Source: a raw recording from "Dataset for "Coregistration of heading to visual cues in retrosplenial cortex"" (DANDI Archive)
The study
Awake mice are head-fixed under a two-photon microscope in a round, air-floated chamber with visual cues on its wall. The authors ask how retrosplenial cortex aligns the sense of heading with visual landmarks.

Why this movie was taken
It is one of many recordings of activity while heading relative to the wall changes; nobody chose it for what it shows. Female mouse SKKS091 (TITL-GCaMP6s, Slc17a7-Cre) expresses GCaMP6s in excitatory neurons, brighter when calcium rises from firing. One grayscale fluorescence panel, about 780 µm wide (1.63 µm per pixel). A motor turns wall and floor together, in the first rotation block, lit according to the protocol. Heading stays near 0° until about 4.5 s, then decreases at roughly 20° per second, slowing briefly around 21-24 s; full turns end at 24.1, 41.6 and 59.1 s. Cue positions were not recorded. The clip runs 0-59.6 s: 150 frames, 0.4 s apart, each averaging 4 raw frames (1-600 of 5100), timed at 10 frames/s although the file states about 20. Central crop, reduced and lightly smoothed; sideways motion corrected, focus shifts remain; fixed contrast; view may be rotated or mirrored.

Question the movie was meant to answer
Does the activity of these neurons vary with heading as the chamber turns, and if so, how?

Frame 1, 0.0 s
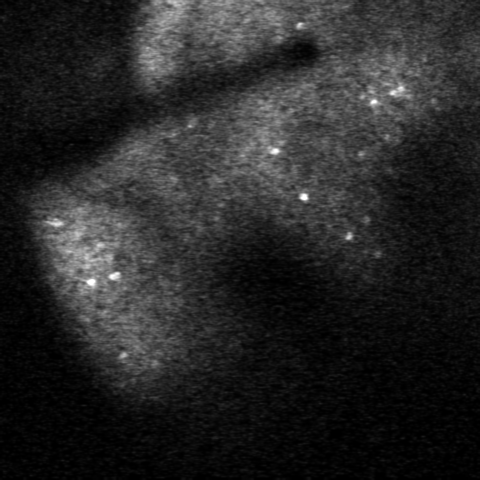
The excitatory neurons here belong to mouse cortex, in a study of retrosplenial cortex, and they carry GCaMP6s, so a cell brightens when spikes let calcium in and fades over a second or more afterwards. In other work, retrosplenial cortex receives head-direction signals from the anterior thalamus and scene information from visual areas, and some of its neurons fire over a limited range of headings. Because the head is fixed, turning the wall and floor gives the semicircular canals no rotation to sense. In other head-restrained mice, rotation-sensitive retrosplenial cells responded to visual motion alone, but more weakly than to vestibular stimulation [PMC8823706]. Any heading response here must probably come from the visual cues, image motion, the moving floor or the animal's own stepping. A heading-tuned cell should flare at the same angle on each turn, whereas an arousal- or movement-driven cell need not.

The chamber is still near 0°, so this is a baseline. About ten soma-sized cells, roughly 10-15 µm across, stand out from a dim, fine-grained haze that is probably neuropil and unresolved cells; most neurons are therefore quiet, weakly expressing or out of focus. One frame cannot tell whether the bright cells are firing or simply hold much indicator. The dark band ending in a darker spot is probably a surface vessel, whose blood absorbs light, so darkness there does not mean silent neurons.

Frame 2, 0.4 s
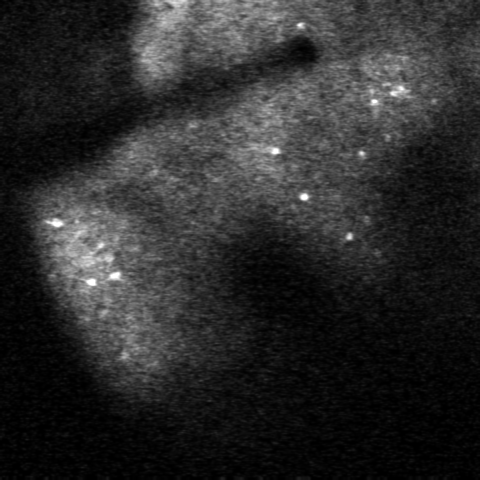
The excitatory neurons are already active or brightly labelled while the chamber stands still, and the clearest single-cell rise is small. One cell in the central region, toward the field's far side, nearly doubles its glow in 0.4 s, a speed GCaMP6s can reach after a short burst of spikes. The neuron at the edge of the labelled tissue, already bright at 0.0 s with a short process, probably a dendrite, gains only about a third, so it was firing or indicator-rich before and has not just switched on.

Fluorescence in the haze between cells also rises by about a tenth across the whole field, on both sides of the vessel, and the edge neuron's outline fills in. A small focus or brightness shift could therefore account for part of its gain. The two bright cells nearest it change by only about a fifth or less. If its rise was a fresh burst, the extra glow should decay over the next second or two.

The chamber has not begun to turn, so any firing here is spontaneous or tied to the animal's state or movement, and not to a change in heading.

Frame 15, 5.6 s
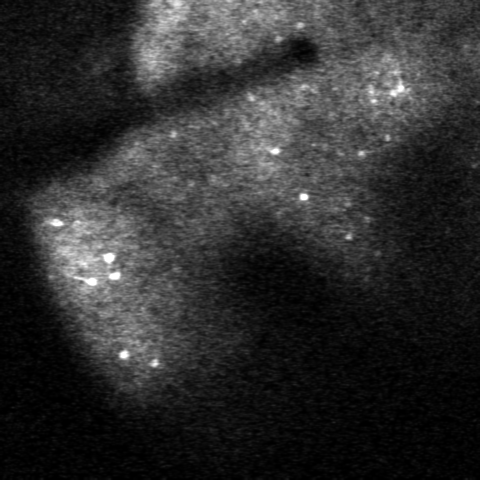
Different excitatory neurons become active before and just after the turn begins. Beside the bright pair in the densely labelled patch, a third neuron rises from near background at 0.4 s to a bright soma by 2.0 s and stays bright. Its neighbours do not rise with it, so a burst followed by continued firing is likelier than a focus shift. Because it starts while the chamber is near 0°, turning cannot have triggered it, though tuning to that heading remains possible.

At the far tip of the patch, one soma stays dim through 4.8 s and flares by 5.6 s, about 20° into the turn, while its neighbour, already faintly visible at 3.2 s, also strengthens. Motion onset, heading, stepping or arousal could each drive this; later turns may separate them. A few dim cells near the vessel appear around 4.0 s, before motion, and mostly fade.

The edge neuron never decayed as a single burst should, so sustained firing or high resting fluorescence now fits better.

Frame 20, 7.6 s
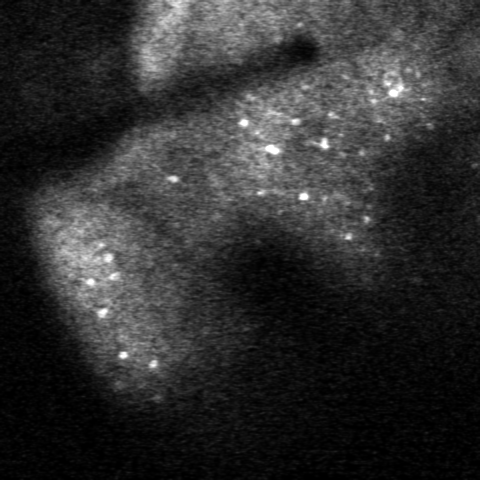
The active set of excitatory neurons changes as the heading swings from about −20° to −60°. The edge neuron fades to near background between 5.6 and 6.8 s, a pace that fits GCaMP6s after firing stops, so its glow was mostly activity and not high resting fluorescence. The trio deeper in the same patch dims from about 6.8 s, including the one that rose before the turn.

Others switch on one after another: a neuron between the two labelled regions by 6.4 s, one near the central bright cell by 6.8 s with a process, probably a dendrite, visible at 7.2 s, then several more by 7.6 s, including one inside the fading patch. The central cell's signal also widens, perhaps as an abutting neuron joins.

Staggered onsets beside a steady soma argue against one focus shift or a single arousal surge. Successive heading preferences would produce this handover, but so could changing image motion or stepping; the test is whether the order repeats on later turns.

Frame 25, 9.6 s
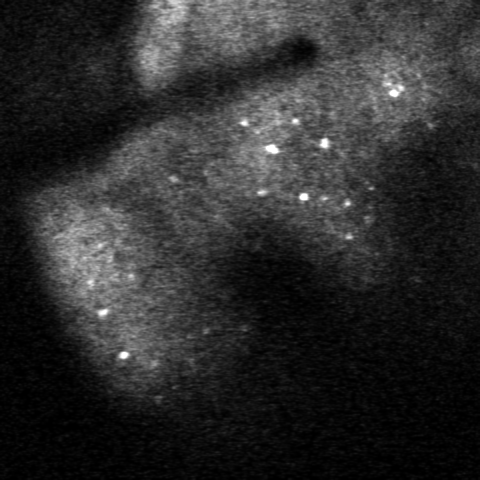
Several excitatory neurons that were active early in the turn quieten at different speeds while others keep firing, as heading moves from about −60° to −100°. The neuron between the two labelled regions, on by 6.4 s, fades from about 8.0 s and is faint by 8.8-9.6 s without returning fully to its earlier level. GCaMP6s decay lags spiking, so its strong firing probably lasted over roughly 40° of turning or less. The upper cells of the dense patch also decline, two nearly to background by 9.6 s and one still faintly lit. A neuron toward the far edge of the central group does the reverse, faint at 8.0 s and distinct from 8.4-8.8 s onward.

The neuron beside the central pair keeps a bright soma, but its process fades by 8.4 s. Calcium clears faster from thin dendrites, though a small focus shift could also hide it.

Two patch neurons nearer the tip dim around 8.4-8.8 s and recover by 9.2-9.6 s; this shared dip could be focus. The steady central cells still argue against focus explaining every change. This continued handover suits heading tuning, but one pass cannot establish it.

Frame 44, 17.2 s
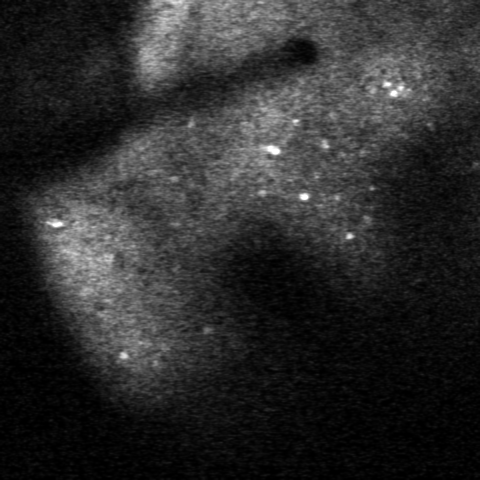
The population of active excitatory neurons keeps turning over as heading moves from about −100° to −260°. In the dense patch, a bright neuron near the tip fades by 12.0-13.6 s while its neighbour stays lit but dims. At the patch's opposite end the edge neuron, in the same place and with the same process, switches back on around 12.0 s, about −150°, and is still bright at 17.2 s. It was also active at 0°, so a single narrow preference would not explain it. One of the trio that had dimmed earlier lights again at 14.0-15.2 s, about −185° to −210°, without its two partners.

In the central group, one soma weakens after 10.8 s and stays dim, another glows mainly from about 10.4 to 14.8 s, and a third, near the far margin, is lost by about 12-13.6 s and bright again from 16.0 s.

The central pair's dip at 12.8-13.6 s and recovery by about 14.0 s may be a focus shift, since faint cells near the vessel appear meanwhile; a nearby soma stays bright throughout. That persistent cell shows little modulation so far, though saturation could hide some. The first turn is not yet complete, so tuning remains untested.

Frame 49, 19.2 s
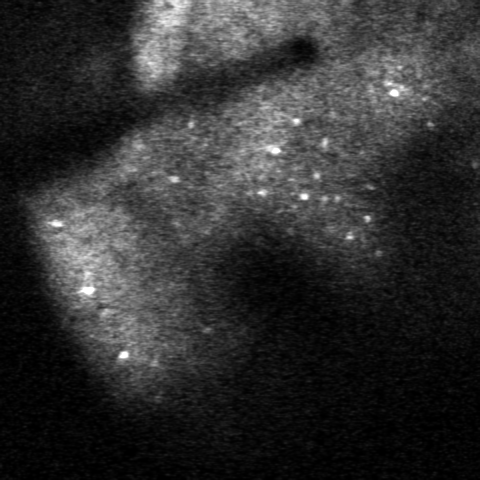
Another set of excitatory neurons becomes active as heading moves from about −260° to −303°. In the middle of the dense patch, one soma is barely visible at 17.2 s, brightens in steps through 18.4 s and stays bright to 19.2 s. Such a build-up fits continued firing better than one brief burst, while the edge neuron nearby stays lit. It lies about one soma width from the nearest member of the trio that dimmed after the turn began, and it was dark while that cell was lit, so it is a neighbour newly recruited and not the same neuron returning.

In the central group, onsets are again staggered: one soma between the pair and the vessel strengthens from 18.0 s, a smaller one peaks near 18.4 s, and one toward the far margin emerges by 18.8-19.2 s. The neuron between the two labelled regions relights at 19.2 s. One member of the central pair fades meanwhile, and the persistent neuron beyond it barely changes.

Faint cells near the vessel vanish and return by 19.2 s, so focus may explain those. Heading, image motion and stepping remain unseparated until this angle recurs.

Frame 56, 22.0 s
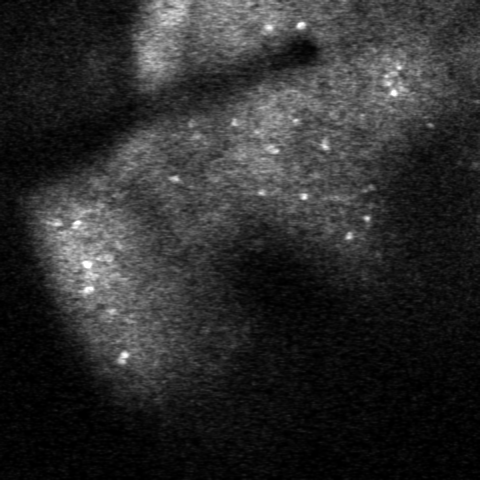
The excitatory neurons give a first hint that activity may return with heading, as the chamber moves from about −303° to roughly −345°. Across the vessel, the neuron that was lit near 0° at the baseline and faded early in the turn comes back at 20.4-20.8 s, about −330°, and stays bright. A second neuron there, dark at the baseline, switches on from 20.0 s. Both rise before the slowing at about 21 s, so slowing did not trigger them. One recurrence could still be chance.

In the dense patch, two somas brighten above the one that built up earlier, so that three lie in a row by 20.8 s. They stand some 15-50 µm from the trio active at 0° and are different neurons, so they bring no evidence of return. The middle one is already faint at 22.0 s. The edge neuron dims by about a quarter after 20.8 s without going dark, as a neighbour about 30 µm away lights at 21.2 s.

Centrally, a small soma near the vessel flares at 19.6-22.0 s. The bright central soma dims, and from 21.6 s the persistent neuron also loses about a fifth, so a focus shift or a drop in drive cannot be excluded here.

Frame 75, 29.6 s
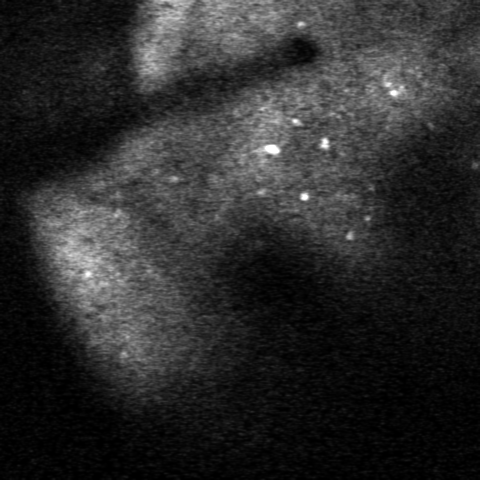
The excitatory neurons now give the clearest sign so far of a repeated handover, as heading runs from about −345° through a full turn to roughly −115° of the second. The edge neuron stays bright to 24.4 s, near 0°, and is faint by 26.0 s, about −40°, much as in the first turn. One true member of the early trio relights at 24.8 s and is fading by 27.2 s. The bright central soma and the neuron beside it strengthen by 25.6 s, about −30°, near their first-turn onset angles.

A motion trigger remains open, however, because the chamber, slowed to under 10° per second, returns to about 20° per second at 24 s. Both handovers therefore follow a speed increase at nearly the same heading.

The match is incomplete. The other two trio members stay dark, the row beside them behaves differently, and its middle soma strengthens by 28 s and is still lit at 29.6 s. The tip neurons are dim by 27.2 s, far earlier in the turn than before.

The persistent neuron falls to less than half its earlier signal at 24.8-25.6 s and recovers abruptly at 26.4 s, so it is modulated after all. Repeating scenes, stepping, speed or focus could contribute.

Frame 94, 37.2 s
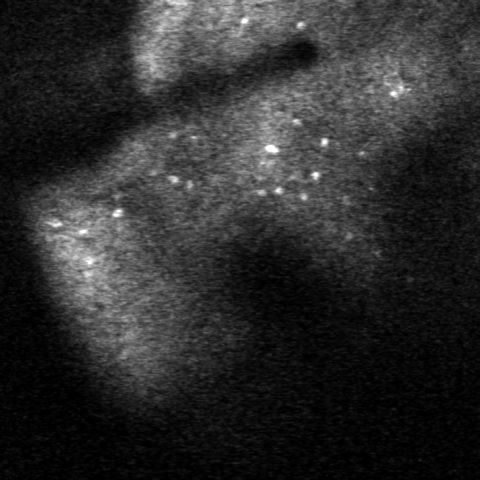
The edge neuron's activity looks broad and shifting, and does not need two separate heading ranges. Dark near −110°, it is only faint at 30.8 s but bright by 33.6 s (about −195°), and it stays lit to −270°. On the first turn it came on near −150° and then stayed lit, with flickers, past −345° and through 0°. A single very broad range would cover both, though its onset came about 40° later this time. Stepping locked to the rotation remains possible.

Other excitatory neurons keep handing over. Two at the central group's far margin fade from about 32.0 s and are nearly lost by 33.2-33.6 s, somewhat later in angle than on the first turn, and neither has clearly recovered by −270°, unlike before. One lower central soma strengthens by 33.6 s and its neighbour peaks by 36.0 s, while a small row lights between the two labelled regions. In the upper dense patch a neuron not seen on the first turn builds up from about 30 s and becomes one of the brightest there, and another appears across the vessel.

The persistent neuron declines from 32.8 s, but the intense central soma stays bright throughout, so focus cannot easily explain these opposing changes. Recurrence is therefore real but imperfect.

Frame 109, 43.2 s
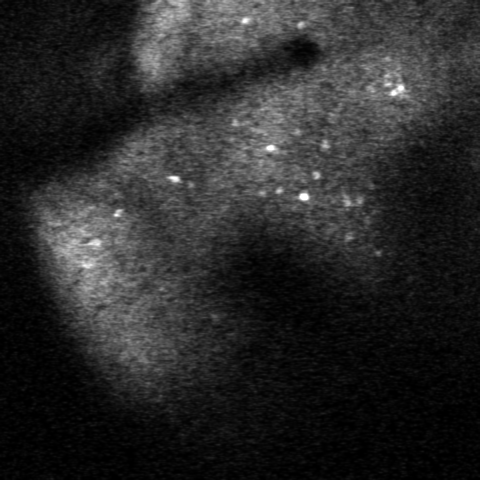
The excitatory neurons show how unreliable the repetition is, as heading runs from about −270° through 0° to roughly −33° of the third turn. The edge neuron declines from about 37.6 s and is dark by 42.4 s, whereas on the previous pass it stayed bright through −345° to about 0°. The early patch trio does not reassemble either: one soma of the later row stays lit, then dims as a neighbour appears by 43.2 s. No burst of new central activity follows 0°. The chamber kept a steady 20° per second here, unlike the two earlier passes, where motion began or sped up, so a speed change may have shaped the earlier handovers.

Some responses do return. A small central soma near the vessel is lit from 38.4 s (about −295°) until after 0°, and it also flared at about −310° to −350° on the first turn. The persistent neuron, down to less than half at 38.4 s, recovers by 39.2-40 s and is among the brightest cells by 43.2 s.

Two somas beyond the intense one dim by 39.6-41.2 s, a lower pair weakens after 40.4 s, and the neuron between the labelled regions brightens by 37.6 s and persists. These opposing changes argue against focus alone.

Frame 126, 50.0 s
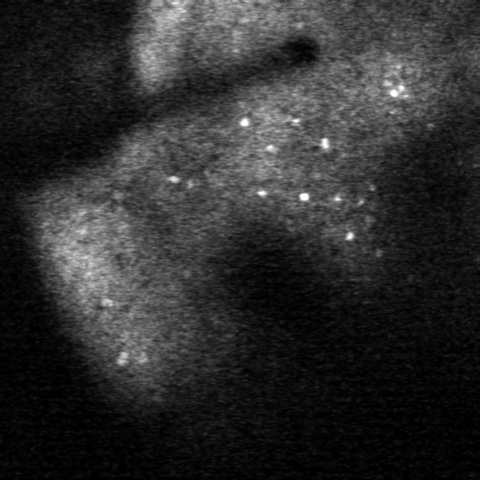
The excitatory neurons hand over again as heading runs from about −33° to −173° of the third turn, with some parts close to earlier turns and others not. Two of the upper patch somas fade by 47.6 s (about −123°), but another above them, on from about 45 s, stays faintly lit, so the patch does not fall silent as it nearly did before. The tip neurons do not match either. They are faint at 46.4 s and distinct only from 48.8 s, near −150°, whereas on the second turn they had dimmed by −60°. A neuron across the vessel also fades by about 47.6 s.

In the central group, one lower soma strengthens by 44.0-44.4 s and stays on, and another farther up peaks near 47.6 s. Between 48.8 and 50.0 s, three separated neurons brighten together while the persistent neuron stays bright. The same three lit together at 7.2-7.6 s, but at about −60° and not −165°. Cells that keep company at two headings roughly 100° apart suggest a shared input, such as behavioural state or a bout of stepping, more than a fixed heading preference, although a focus shift could add to it.

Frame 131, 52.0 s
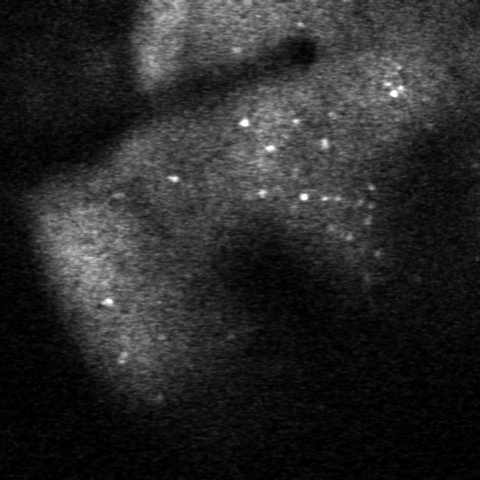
The excitatory neurons hand over again as heading runs from about −173° to −214° of the third turn. A neuron toward the central group's far margin fades steadily from 50.8 s and has lost more than half its glow by 52.0 s, about −214°. The same cell was lost near −150° on the first turn and −190° on the second, so the loss recurs but comes later each time, which a fixed heading preference would not produce. The gradual decline suits calcium clearing after firing slows.

In the dense patch, a neuron above the tip jumps from dim to bright by 50.8 s and stays lit, while one tip neuron fades and the other dims. Centrally, one soma flares at 51.2 s and a small cell appears beside the persistent neuron, which holds. Such opposed, staggered changes favour separate firing over focus. Across the vessel, a neuron next to the dark band lights at 50.4 s and stays faintly visible.

The edge neuron remains dark, although on both earlier turns it was bright at this angle. Its activity is therefore not fixed by heading, even over a broad range.

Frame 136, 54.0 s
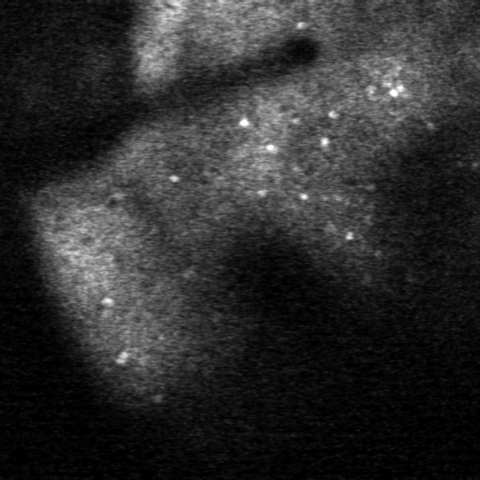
The excitatory neurons hand over only partly as heading runs from about −214° to −255° of the third turn. The far-margin neuron that had just faded is distinct again by 53.2 s and bright at 54.0 s, as expected from renewed firing. A row of small cells above it weakens, and the persistent neuron at the end of that row dims from 52.4 s and is down by about a quarter at 54.0 s. It also dimmed late in both earlier turns, so a lower output over the second half of the turn is becoming one of its more repeatable features. Two central somas nearer the vessel stay bright, so focus alone fits poorly.

In the dense patch, the tip pair dips at 52.8 s and recovers by 53.6-54.0 s, while the neuron above it stays lit. A soma farther up the central group shows clearly only at 54.0 s, so its onset is tentative.

The edge neuron is still dark near −255°, although it was bright there on both earlier turns. A fixed response to heading cannot easily explain this omission; behavioural state, stepping or a slow focus drift could contribute.

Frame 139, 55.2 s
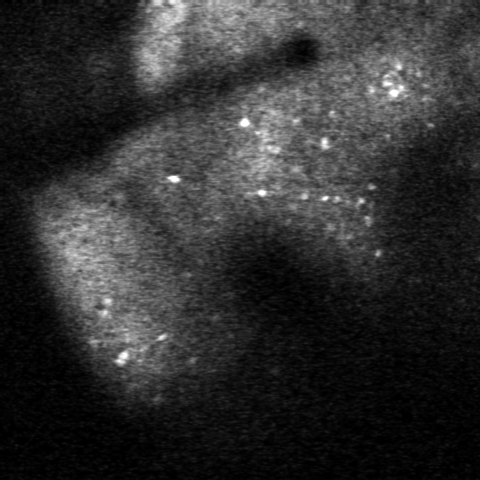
The excitatory neurons swap partners within the central group as heading moves from about −255° to −280° of the third turn. The low far-margin neuron that lit by 53.2 s dims at 54.4 s and is nearly lost by 55.2 s, so its renewed firing was brief. The formerly intense soma nearer the vessel also fades, while one below it and the neuron between the labelled regions strengthen. The small row of cells that had weakened is back by 54.4-54.8 s and stays lit. Two cells of this row were also lit at about −175° to −310° of the first turn, but hardly at all on the second, so they are at best an inconsistent response.

The persistent neuron at the end of the row keeps falling, to about half its usual signal, as the row brightens beside it. These opposed changes between cells tens of micrometres apart fit separate firing, although a small focus shift may contribute. The soma farther up, clear only at 54.0 s, is already faint.

In the dense patch, the tip pair stays lit and a small soma with a thin process, probably a dendrite, becomes visible nearby at 54.4-54.8 s.

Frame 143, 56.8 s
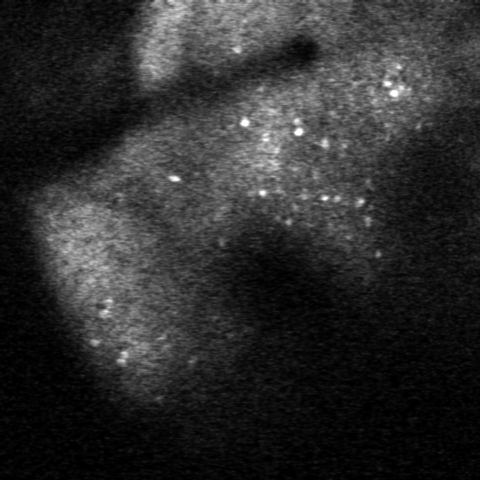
Two adjacent excitatory neurons in the central group switch on one after the other as heading moves from about −280° to −313° of the third turn. The one nearer the vessel strengthens at 55.6 s. Its neighbour, about 15-20 µm away, goes from background to intensely bright between 55.6 and 56.0 s and stays lit to 56.8 s. The fast onset and sustained glow suit a burst followed by continued firing, and steady cells on either side argue against focus.

A soma closer to the vessel-side haze brightens at 55.6 s and weakens by 56.8 s, probably a short burst. The small row stays lit, though a cell beyond its end fades and the persistent neuron continues down to about a third of its usual signal.

In the dense patch, the tip pair and nearby thin process dim while a marginal neuron becomes visible.

One neuron across the vessel brightens at 56.8 s. It is the cell that lit at about −180° of this turn, and it lies some 60 µm or more from those that came on there late in the first turn, so it is not their recurrence. Those two stay dim, although the heading matches.

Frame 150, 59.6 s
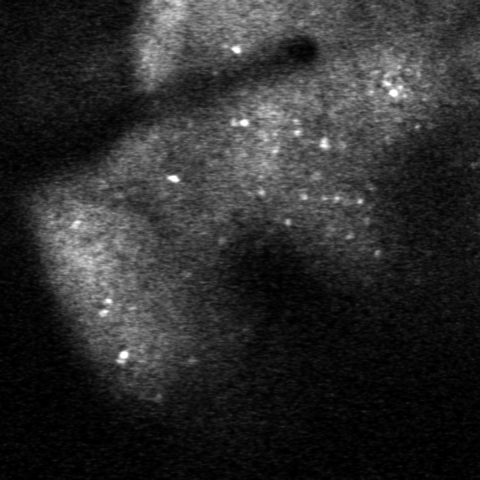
The excitatory neurons bring back a little of the activity seen on earlier passes, as heading runs from about −313° to just beyond the third full turn. At the upper end of the dense patch a soma dark at 57.2 s is bright by 58.0-58.4 s (about −340°) and dims somewhat by 59.2-59.6 s. It lies about 30 µm from the edge neuron, which stays dark, and is the neighbour that lit at −340° of the first turn; on the second turn it was silent there. A small central soma near the vessel also lights from 57.6 s (−330°), as it did late in both earlier turns, and is the most consistent candidate for a heading response.

The tip pair rebounds by 57.2 s. Across the vessel, the neuron that brightened at 56.8 s strengthens and stays lit. Centrally, the neuron that lit intensely at 56.0 s dims from 58.4 s while a small cell appears elsewhere; these opposed changes favour separate firing over focus. The persistent neuron reaches its lowest level near 58.4 s.

Activity varies during the turns with only partial recurrence, so heading modulation, if present, is confined to few cells or depends on state. Visual scenes and stepping remain possible drivers.

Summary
Excitatory cortical neurons report firing through GCaMP6s, whose slow decay smears activity over tens of degrees at this turning speed. The semicircular canals sense no chamber rotation, so any heading signal must probably come from vision, the moving floor or stepping.

A small set was active at 0°, and one patch neuron rose by 2.0 s, before motion. From about 5.6 s, neurons switched on and off in staggered succession. Part of the early-turn handover returned at 24-28 s: the edge neuron faded, one of the early patch trio relit and faded, and the brightest central cells strengthened. The third turn's start did not resemble it. The first two followed a start or speeding-up of the chamber, whereas the third pass through 0° ran at steady speed, so a speed change could explain the repeat as well as heading could. Opposed changes among neighbours argue against focus as the sole cause.

The "persistent" central neuron was not constant. Its signal fell to between a fifth and a half of its usual level late in every turn, near 25, 38 and 58 s, and recovered after the first two.

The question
Partly. Activity varies as heading changes, but little of it recurs reliably over three turns. The best candidate is a small central neuron near the vessel, lit at about −310° to −350°, −295° to past 0°, and −330° to past 0° on the three turns. It was dark at the stationary 0° baseline, so motion or the preceding view may also matter. A patch neuron lit at about −340° on the first and third turns but not the second.

Against strict tuning, the edge neuron was active from −150° through 0° on the first turn, from about −195° to −300° on the second, and not on the third. A far-margin neuron was lost at −150°, −190° and −214° on successive turns. Three central neurons switched on together at about −60° of the first turn and −165° of the third. Of 43 cells compared across turns, three passed a 5% test against shifted headings, when about two would by chance. Three turns, in one direction and without cue positions or stepping records, cannot separate heading from scene, movement or state.

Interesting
1. One central neuron is undetectable at the stationary baseline, comes on about 2 s into the turn, dims around 0° between the first and second turns, and strengthens again soon after the chamber regains speed. On the third turn it stays dim until about −110°. It may combine rotation speed, state and direction. Confidence is moderate. Repeated stops, both turning directions, darkness and tracked paw movements would test this.

2. The neuron between the labelled regions flashes early and late in the first turn, then stays strong from 37.6 s to the end. This could be a slow gain change, growing familiarity with the cues or focus drift, since fine background structure also drifts slowly. Confidence is low to moderate. The remaining recording, with an activity-independent marker to track depth, could distinguish these.

3. A row of small cells beyond the persistent neuron is partly lit at 12-20 s, largely absent on the second turn, and lit together at 54-60 s, when the persistent neuron is low. They may share input, or some may be cut processes or cells brought into focus together. Confidence is low. Volumetric imaging and trace correlations after neuropil subtraction would help.

